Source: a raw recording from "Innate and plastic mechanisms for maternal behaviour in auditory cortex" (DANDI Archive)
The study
Mouse pups away from the nest emit ultrasonic distress calls, and virgin females can come to retrieve them while co-housed with a mother and litter. The authors imaged calcium in excitatory or inhibitory neurons of the auditory cortex of female mice during pure tones, recorded pup calls, and calls morphed to be faster or slower. They ask how much cortical sensitivity to calls is innate and how experience and oxytocin shape it.

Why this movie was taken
It is a baseline recording of a pup-naive C57BL/6 virgin female, before co-housing; the same mouse was also imaged after she began retrieving. Tempo-morphed pup calls (changed interval between syllables) were played, but sound times are not stored. In vivo two-photon imaging, one grey panel: a calcium indicator (type not recorded) in inhibitory neurons brightens as calcium rises with firing. The clip is 232 frames, about 0.26 s apart, 0 to 59.14 s, an excerpt (raw frames 27-260 of 820). A 3-frame running mean (0.8 s) and 0.9 px smoothing blur fast events. Contrast is fixed; motion and bleaching are uncorrected; scale is not recorded; the picture may be rotated or mirrored.

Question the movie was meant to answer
How, if at all, does activity of inhibitory neurons in a naive female's auditory cortex vary with the tempo of pup calls?

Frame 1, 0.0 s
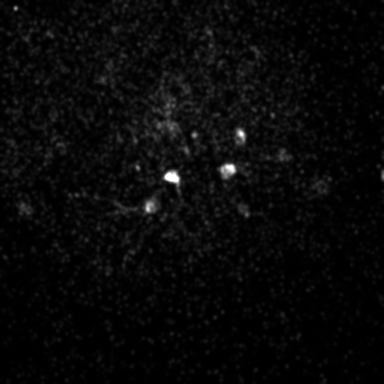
Inhibitory interneurons in the auditory cortex of a pup-naive virgin female carry the calcium indicator here, so the few labelled cell bodies sit among many unlabelled, mostly excitatory neurons. Interneurons are a minority in mouse cortex, which fits the sparse scatter of somata. When such a cell fires, voltage-gated channels admit calcium and the indicator brightens; the GABA it releases restrains neighbouring pyramidal cells and sharpens when, and to which sounds, they respond. In other auditory cortex work, parvalbumin and somatostatin interneurons follow sound timing differently, but this label does not separate subtypes. The experiment asks whether changing the interval between pup-call syllables changes this inhibition before the female has any maternal experience.

At the start, four somata in the central cluster stand out. The brightest sends a short process away from its body, and the dimmest of the four lies beside a thin neurite that is probably its dendrite. Fainter cells around them are probably quieter, weakly expressing or slightly out of focus, and the diffuse haze probably comes from neuropil. One frame cannot separate high calcium from high indicator expression, so this brightness gives each cell a starting level, not evidence of a call response.

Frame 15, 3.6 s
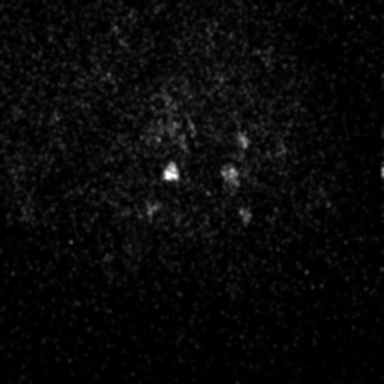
The interneurons show no shared calcium rise in the first 3 s: the surrounding neuropil stays nearly level while the cells vary separately. The right-central cell brightens to about 1.5 s and then declines, as it would if it cleared calcium after a little firing, with pumps and exchangers removing the ion over a second or so. The uppermost and lower-left cells fluctuate with only a slight downward trend.

The larger change is sudden. Between 3.1 and 3.3 s the right-central, uppermost and lower-left cells together lose about a third of their signal, and the brightest cell follows by 3.6 s. As it happens, the brightest soma changes from oval to a tall triangle, its process and the dendrite beside the lower-left cell are lost, and the neuropil does not fall with the cells. The brain has probably jolted, so different slices of these cells are being sampled. This drop is not evidence of reduced inhibition.

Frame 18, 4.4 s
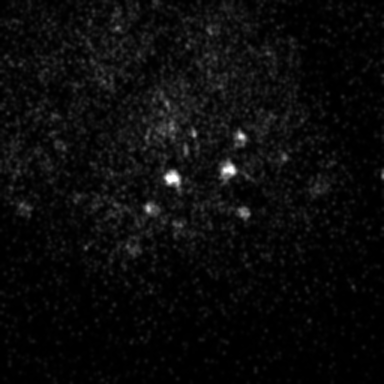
The inhibitory network probably undergoes a shared calcium rise here, on top of tissue movement. The diffuse neuropil, made of the labelled cells' fine dendrites and axons, brightens by about a third from 3.3 to 4.4 s, and it does so across most of the field, far from any soma. A small change of depth swaps one slice of neuropil for a similar one, so it should not brighten so broad an area; many neurites gaining calcium at once would. A sound could drive this, but sound times are not stored.

The somata rise too, less cleanly. The brightest cell is tallest at 3.8 s, then rounds up and regains its lower process by about 4.1 s, so part of its recovery is the tissue settling after the jolt. The right-central interneuron gains most, more than doubling by 4.4 s. Settling and firing probably both contribute to that gain.

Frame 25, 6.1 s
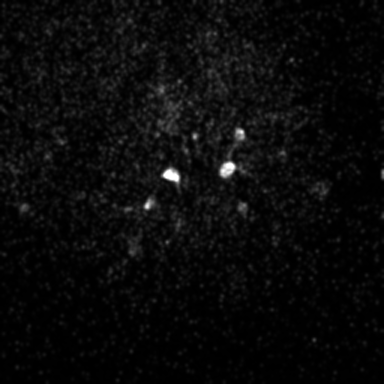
The shared calcium rise is now decaying, with each interneuron keeping its own time course. The neuropil falls steadily from its 4.4 s peak. The lower-left, lower-right and faint lower somata peak between about 4.6 and 5.1 s and then dim, two of them by a third or more, by 6.1 s; calcium clearance over about a second would look like this. The right-central cell instead keeps climbing and sharpens into a rounded body with a mottled, slightly darker interior, as expected if the slice crosses its nucleus, from which many calcium indicators are excluded. It may go on firing, or may still be moving into focus.

Slow movement is also present, because dendrites come and go in sequence. The lower-left cell's long neurite is clearest near 5.1 to 5.4 s and runs into the soma, supporting the guess that it belongs to that cell, then shortens to a stub. From 5.6 s another process bridges the right-central and uppermost cells; it could be a dendrite of either, and does not show a synapse.

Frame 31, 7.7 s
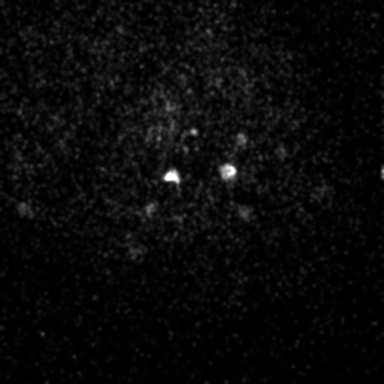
The interneurons continue to lose signal after the shared rise, though not all of them. The uppermost cell and the lower-left cell fade by about 40% over 1.6 s, and the neuropil keeps declining slowly, so calcium clearance is a reasonable part of the explanation. Their neurites go with them: the process bridging the uppermost and right-central somata is hard to follow after about 6.9 s, and the lower-left dendrite is nearly gone by 7.7 s. Drift out of focus would remove soma and neurite together in the same way.

Other cells do not follow. The far-left soma brightens until about 7.2 s, the lower-right cell is unchanged, and the brightest cell keeps its broad shape and lower process. The right-central soma holds until about 7 s, then dims slightly along its lower side, leaving a brighter arc around a darker spot, probably cytoplasm beside the nucleus. Cells with different firing, or at different depths, would both separate like this.

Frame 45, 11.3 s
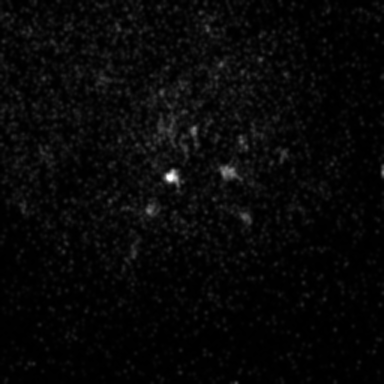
The interneurons recover and then fade within about 3.5 s, and movement through focus still explains most of it. The uppermost cell regains brightness until about 10.0 s and the lower-left cell until about 9.5 s, so their earlier fading was not lasting loss of indicator through bleaching. The two main somata stay bright meanwhile, and a thin process, probably a dendrite, emerges from the right-central cell by 9.0 s.

The decline is faster. The right-central soma weakens by 10.8 s and is dim and ragged by 11.3 s, as the uppermost cell nearly disappears and the brightest soma shrinks. Yet the short neurites above the brightest cell lengthen at the same moment, as expected if the plane leaves the cell bodies and enters their processes. Calcium clearance after firing could deepen the right-central cell's drop, but would not sharpen nearby neurites. Neither phase can be assigned to a call or its tempo.

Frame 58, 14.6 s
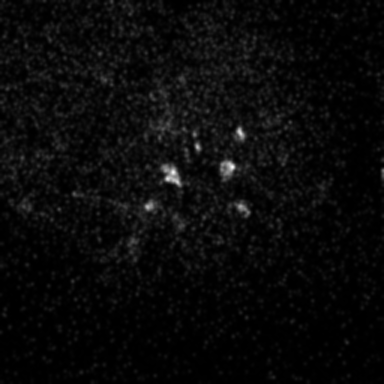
The interneurons diverge and then rise together, and the neuropil rises with them. From 11.3 to 12.8 s the uppermost cell recovers while its right-central neighbour fades, almost vanishing by 13.6 s. The neuropil is flat and low meanwhile. Opposite changes in neighbours could reflect independent firing, or one inhibiting the other, but a shifting plane that enters one soma as it leaves the other is simpler.

From 13.6 s the neuropil brightens across nearly the whole field, reaching about a third above its starting level by 14.6 s and starting some 10 s after the first such rise. This is probably a second shared calcium rise. The right-central cell returns as a bright rim around a darker centre, consistent with its nucleus.

Movement accompanies it. The brightest cell dims to a tall triangle at 13.8 s, then becomes a two-lobed body with a tapering process as the tissue shifts sideways, so its recovery is partly refocusing. A sound that both drives neurons and makes the animal twitch would explain the pairing, as tones do in other mice (PMC13326863).

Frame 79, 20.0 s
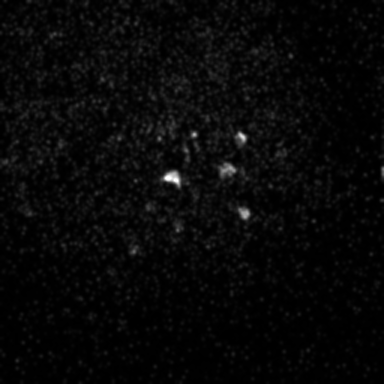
The second shared calcium rise peaks and then lasts about 4 s, with the interneurons joining and leaving at different times. The neuropil tops out at 15.1 s, stays raised until about 18.4 s, then falls back to its low level by 20.0 s. The right-central and faint lower somata peak at about 15.9 s and the lower-left cell slightly earlier, while the uppermost cell strengthens until about 18.9 s. The lower-right cell becomes compact and is brightest near 19 s, so it follows the others or drifts into focus.

The late fall is shared: from 18.4 to 20.0 s the right-central and uppermost cells dim with the neuropil, as they would if firing had stopped and calcium was clearing. Depth still matters for shape. The right-central cell shows a ring around a darker centre at 17.4 s, probably its nucleus, then turns ragged, and the lower-left dendrite vanishes early. The brightest cell hardly follows the others, so the response is not uniform, and no tempo can be attached to it.

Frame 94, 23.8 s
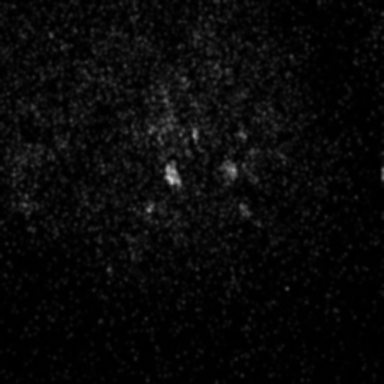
The inhibitory network passes through a quiet stretch and begins to recover slowly. The neuropil sits at its low level until about 21.5 s, then climbs gradually by about a fifth to 23.6 s, which may be unprompted activity. The uppermost and lower-right cells keep fading, so calcium from the previous rise may still be clearing in them, though loss of focus would look similar. The brightest cell dips near 21 s and recovers as a compact oval by 23.0 s. The right-central soma changes its outline repeatedly and brightens modestly around 22.5 s, too weakly to call a firing event.

An abrupt change follows. By 23.8 s the brightest cell dims sharply and becomes a taller, mottled body, while the spot above it stretches into a short neurite and the lower-left cell becomes slightly clearer. Falling calcium alone should dim the soma without lengthening it, so a quick tissue shift is probable, though averaging across frames may exaggerate the elongation. The same brief distortion came at 3.6 and 13.8 s.

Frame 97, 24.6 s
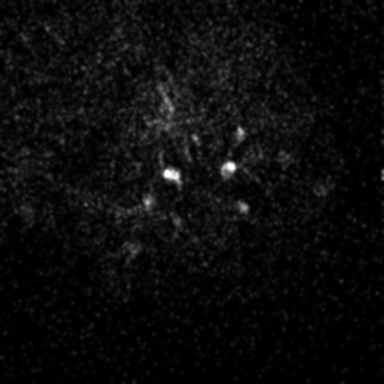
The inhibitory network undergoes its third and steepest shared calcium rise. Within 0.8 s the neuropil brightens by more than a third across almost the whole field, including areas with no soma nearby. Refocusing cannot easily brighten so much featureless tissue, so many labelled dendrites and axons are probably gaining calcium together.

The right-central cell leads the somata, brightening by 24.1 s, before the brightest cell does, and ends with an intense cap beside a dimmer area, probably cytoplasm next to the nucleus. The lower-left cell and uppermost cell follow, and faint somata emerge around the group. Part of this is the tissue settling: the brightest cell contracts from a tall, mottled body to a compact two-lobed one, and the lower-left dendrite and an oblique neurite sharpen.

Similar rises began near 4 and 14 s, so the spacing is close to 10 s, each with a brief jolt. A regularly presented sound that excites these neurons and startles the animal is the likeliest cause. It does not reveal which tempo was played.

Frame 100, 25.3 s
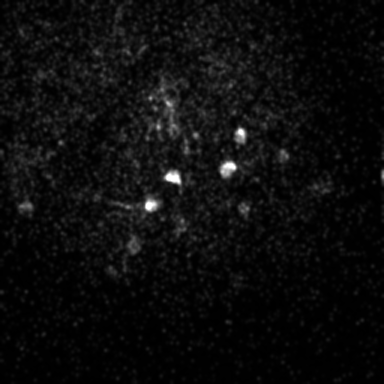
The lower-left interneuron gains most as the shared calcium rise reaches its peak. At 24.6 s it is a dim, diffuse soma; it more than doubles to a compact, intense body by 25.3 s, although it was the dimmest of the prominent four at the start. The neuropil is at its highest over the same 0.7 s, and the right-central, uppermost, far-left and faint lower somata all brighten too. A calcium rise from firing therefore fits better than a change of depth alone, even though the cell's dendrite also sharpens.

Some shift in depth continues. The lower-right cell fades to a mottled patch while the others gain, the brightest cell loses its upper process and turns triangular, and the oblique neurite above breaks into spots by 25.3 s. The right-central cell's cap spreads into an arc, probably around the nucleus. The shared rise resembles a response to a sound, but nothing in it identifies the call's tempo.

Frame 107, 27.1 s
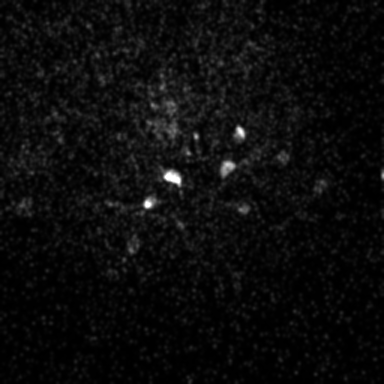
The shared calcium rise begins to decay, and most of the interneurons that gained now lose signal. The lower-left cell falls steadily by about a third from its 25.3 s peak, shrinking to a small bright spot on one side as its dendrite fades from about 26.1 s. The far-left soma falls similarly, and the neuropil declines more gently. The uppermost cell dims after 26.4 s. Calcium clearance after a burst would take about this long, and the neuropil's parallel decline favours it over drift alone.

The right-central cell keeps its bright cap until about 26.1 s, then dims to a thin rim around a darker centre and a pointed grey body by 27.1 s. Falling calcium probably contributes, but the changing outline also suggests a different slice through nucleus and cytoplasm. The brightest cell stays strong and broadens slightly, and the lower-right one is steady, so the decay is not simply the whole field dimming.

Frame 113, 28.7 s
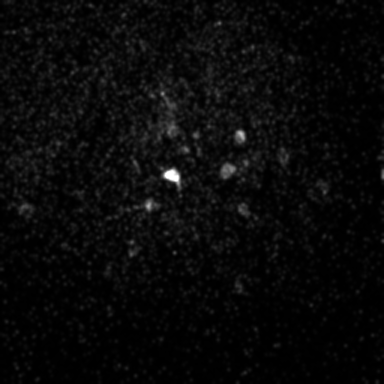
The shared calcium rise ends. The neuropil drops most of the way back to its pre-rise level by 28.7 s, and the lower-left interneuron completes its fall, losing its intense spot between 27.4 and 27.9 s and then holding as a dim, diffuse soma. That cell lost half its peak height in about 2 s, a plausible pace for a calcium indicator as firing stops. A faint trace of its dendrite survives at 28.7 s, so the soma has not simply left the focal plane. The right-central cell declines over the same time to a grey body.

The tissue is probably still moving slightly. The brightest cell regains a thin process below its body from about 28.2 s, a fine neurite emerges on its other side, and a spot within the haze above lengthens into an oblique neurite. The uppermost cell dims until 27.9 s, then partly recovers as a rounder body. The brightest soma looks steady, but it may be saturated, hiding modest calcium changes.

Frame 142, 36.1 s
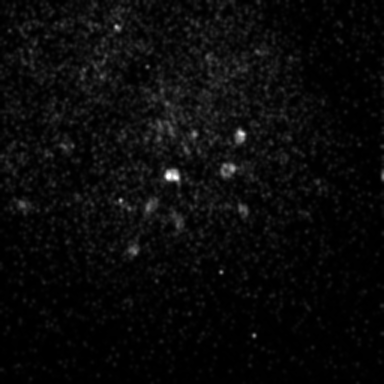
The inhibitory network quietens and then undergoes a fourth shared calcium rise, about 10 s after the third. The right-central cell is already dim by 29 to 30 s, the uppermost weakens from about 30.5 s, the lower-left cell is nearly lost by 33.8 s, and the neuropil reaches its lowest level near 32.8 s. From 33.8 s all three somata and the neuropil climb, the neuropil by about 40% by 36.1 s and more slowly than before. The lower-left cell peaks near 35 s, and the uppermost cell almost triples. The brightest cell gains little and stays dimmer than before.

Movement again marks the start: the brightest soma is briefly taller at 34.1 to 34.3 s, then compact. Earlier, without any neuropil rise, a sideways shift near 31.5 s left the neuropil low, and two neurites above the brightest cell condensed into spots by 32.3 s. Movement alone therefore does not make the neuropil brighten. A repeated sound remains the likeliest driver. By 36.1 s the right-central soma forms a ring, probably cytoplasm around its nucleus.

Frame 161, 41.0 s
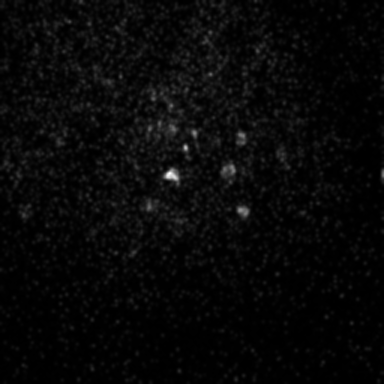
The fourth shared calcium rise decays slowly, over about 5 s, with the interneurons leaving at different times. The neuropil falls from its 36.1 s peak to a low level by 41.0 s. The uppermost cell holds until about 37.4 s, then fades unevenly to a small grey body. The right-central cell peaks near 37.9 s and then dims slowly, mostly keeping its nuclear ring. The faint soma below the cluster persists to 39.4 s and is almost gone by 40.5 s. Calcium clearing as firing stops in one cell after another would give this order, though drift through focus would also thin the faint cells.

The lower-right cell moves the other way, becoming compact and brighter from about 39 s. The brightest cell passes from two lobes to an oval and then a triangle, and two spots above it, probably cut neurites, sharpen from 39.4 s. These changes of shape suggest a shift in depth, but they cannot produce the fall across the whole neuropil.

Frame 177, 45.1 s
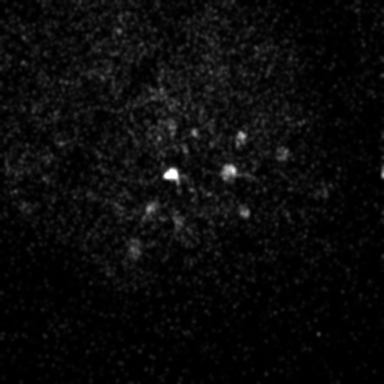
The inhibitory network undergoes its fifth shared calcium rise on schedule, after those beginning near 4, 14, 24 and 34 s. From 44.0 s the neuropil brightens by more than a third within about a second, and the right-central cell doubles, the faint lower soma nearly doubles, and the uppermost and lower-left cells strengthen. A sound repeated about every 10 s is the likeliest cause. A seam between joined trials would make a step, not a rise over a second followed by slow decay as in earlier cycles.

The brief jolt comes with it. At 44.3 s the brightest cell dims and turns tall and mottled, as at 23.8 s, and the right-central cell becomes a stretched ring; by 45.1 s both are compact and bright, and a thin process has returned on the right-central cell's outer side. The animal may be twitching to the sound.

The lower-right cell stays dimmer than at 41.0 s, so cells differ in whether they join or in depth. The regular timing does not reveal which tempo was played.

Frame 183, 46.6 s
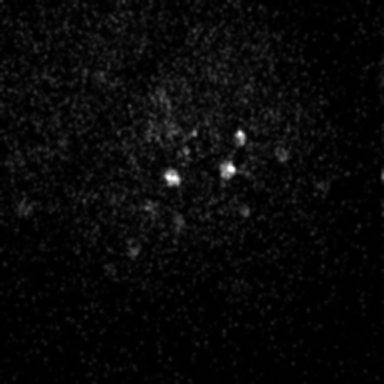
The fifth shared calcium rise is brief: the neuropil peaks at about 45.3 s and is nearly back to its starting level by 46.6 s, faster than after the earlier rises. The lower-left, lower-right and faint lower somata fall with it, as calcium clearance would predict. The right-central cell gains a bright arc by 45.6 s, which then contracts to a spot on its outer side, and the uppermost cell brightens and fills out to 46.6 s, so these two outlast the neuropil. They may keep firing, or may be better placed in depth.

The processes again appear in order. The lower-left cell's long dendrite is clearest near 45.6 s and fades along with its soma, and from 45.8 s a process bridges the uppermost and right-central cells. The same dendrite-then-bridge order followed the rise near 4.4 s, so the tissue probably settles along a similar path after each jolt. A shorter response could mean a different call version, but nothing in the movie identifies it.

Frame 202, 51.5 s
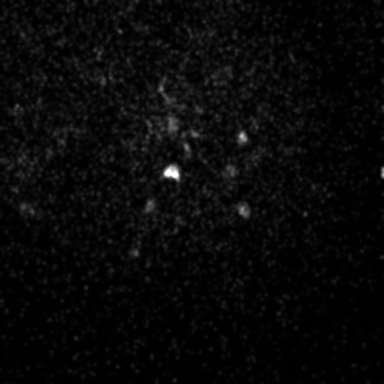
The inhibitory network is between shared rises: the neuropil stays low and flat while single cells change. The lower-left interneuron nearly triples between 46.6 and 47.6 s, keeps that level with its dendrite faintly visible until about 49.2 s, and is dim again by 50.2 s. This could be firing of its own, off the 10 s schedule, or about 2 s in focus; the brightest cell regains its lower process at the same time, so movement cannot be dismissed.

The right-central soma goes from a bright cap at 47.4 s to a broken ring at 48.1 s, a grey body by 49.2 s and a faint trace at 51.5 s. Calcium left by a single burst usually clears faster, so declining firing or drift out of focus fits better. Its lower-right neighbour becomes clearer from about 49.7 s.

The tissue then shifts sideways repeatedly from 49.9 to 51.5 s, yet the neuropil does not brighten. That supports the view that the repeated neuropil rises are more than movement.

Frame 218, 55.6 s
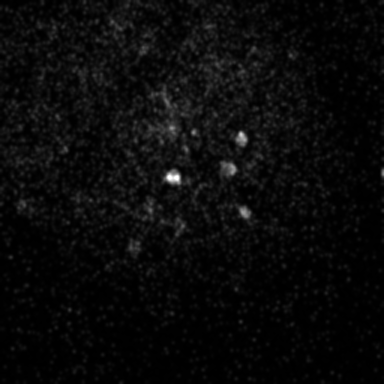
The inhibitory network undergoes its sixth shared calcium rise, again about 10 s after the last. Until 54.3 s the neuropil stays low, the right-central soma is a faint trace, and the uppermost one thins to a weak streak by 54.8 s. The neuropil then climbs by about a fifth by 55.6 s, more slowly than at 24 or 45 s. The right-central cell returns as a broad grey body with a brighter edge, the uppermost cell more than doubles, and this time the lower-right cell brightens too. So regular a timing is better explained by a repeated sound than by spontaneous behaviour.

Movement accompanies it, as before: the tissue shifts between 54.0 and 55.3 s, the brightest cell stands taller at 54.3 to 55.0 s, and by 55.6 s it has lost its lower process and shows two lobes. Faint somata or processes emerge below the cluster.

The lower-left cell gains little, so the cells taking part differ from cycle to cycle. Different call tempos could cause that, but so could slightly different depths.

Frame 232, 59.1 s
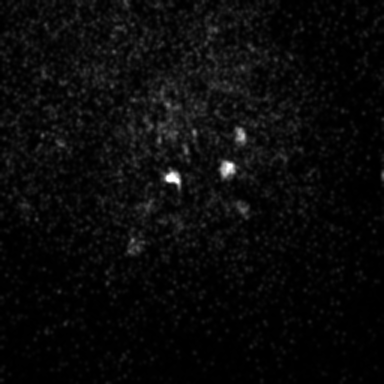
The sixth shared calcium rise is sustained to the end of the clip, and the right-central interneuron shows it most strongly. The neuropil stays raised from 55.6 to 59.1 s, and over the same 3.5 s the right-central cell roughly doubles: a grey body gains a bright cap by 56.8 s, shows a rim around a darker centre, probably its nucleus, at 58.6 s, and is compact and bright by 59.1 s. Sustained firing could build calcium this way, although the changing outline shows that new slices are also being sampled.

The other cells do not build in step. The lower-left cell rises slightly to 56.3 s, shrinks to a small spot at 57.3 s and dims. The faint lower soma peaks near 57.3 s. The lower-right cell fades steadily; inhibition from its neighbours could do this, but a tilting plane is simpler. The brightest cell lengthens its lower process as the oblique neurite above fades.

Across the minute, six shared rises recur about every 10 s, probably responses to sounds, but without sound times none can be assigned to a tempo.

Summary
Sparse inhibitory interneurons, which release GABA to restrain nearby cortical neurons, carry the calcium indicator; firing admits calcium and brightens it. The main event is a repeated, shared rise. The neuropil, the mesh of the labelled cells' own dendrites and axons, brightened by roughly 20 to 60% over its preceding level on this display scale, with the steepest points near 4.0, 14.0, 24.2, 34.2, 44.7 and 55.2 s, about 10 s apart. It did so across most of the field, including areas far from any soma, and decayed over one to five seconds. The right-central and uppermost cells gained each time; other somata joined some cycles. The lower-left cell more than doubled between 24.6 and 25.3 s and lost half its height in about 2 s. The brightest cell is often saturated and joined weakly.

Movement is mixed in. At each rise the brightest soma stood briefly tall, as at 3.6, 23.8 and 44.3 s, and fine structure was blurred for about a second, so the brain probably jolted. Structure usually returned to its earlier quality while the neuropil stayed bright, and shifts near 31.5 s and from 49.9 to 51.5 s brought no neuropil rise. Movement through focus therefore explains much of the change in single cells' outlines and processes, but is a poor explanation for the shared rise.

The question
The movie does not answer it. It does suggest that interneurons of a naive female respond to the sound sequence: the rises recur every 40 frames or so, and the neuropil follows the same 40-frame cycle in another baseline recording of this mouse, in another naive mouse and, most strongly, in an experienced one. The cycle was weak or unclear in a third naive mouse and in this mouse after she had retrieved pups. Sound times are not stored, so the link to sound is an inference, and which tempo came when is unknown. The 10 s spacing is that of presentations, not syllables; 0.26 s sampling and a 0.8 s average would hide locking to individual syllables. Some of the rise could be neural activity tied to a sound-triggered twitch, since tones evoke whisker and body twitches in mice (PMC13326863).

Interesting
1. The shared rises differ in duration. The neuropil stayed above half height for about 2 s near 4 s and just over 1 s near 45 s, but for 4 to 5 s after 14, 24 and 34 s. Slower calls lasting longer could do this; so could arousal or movement. I have low confidence in tempo as the cause. Sound triggers with randomised tempos would test it.

2. A jolt starts with each rise. Sound may drive cortex directly, or through the movement and arousal it evokes. Face and body video, silent trials and spontaneous movements would separate these; I am confident of the pairing, not of its direction.

3. The lower-left interneuron is intense at 25.3 s, hardly joins at 55.6 s, and brightens off schedule from about 47 to 49 s. It might respond only to some call versions and also fire spontaneously, or its depth might differ between cycles. A calcium-independent red marker with depth correction would distinguish these.

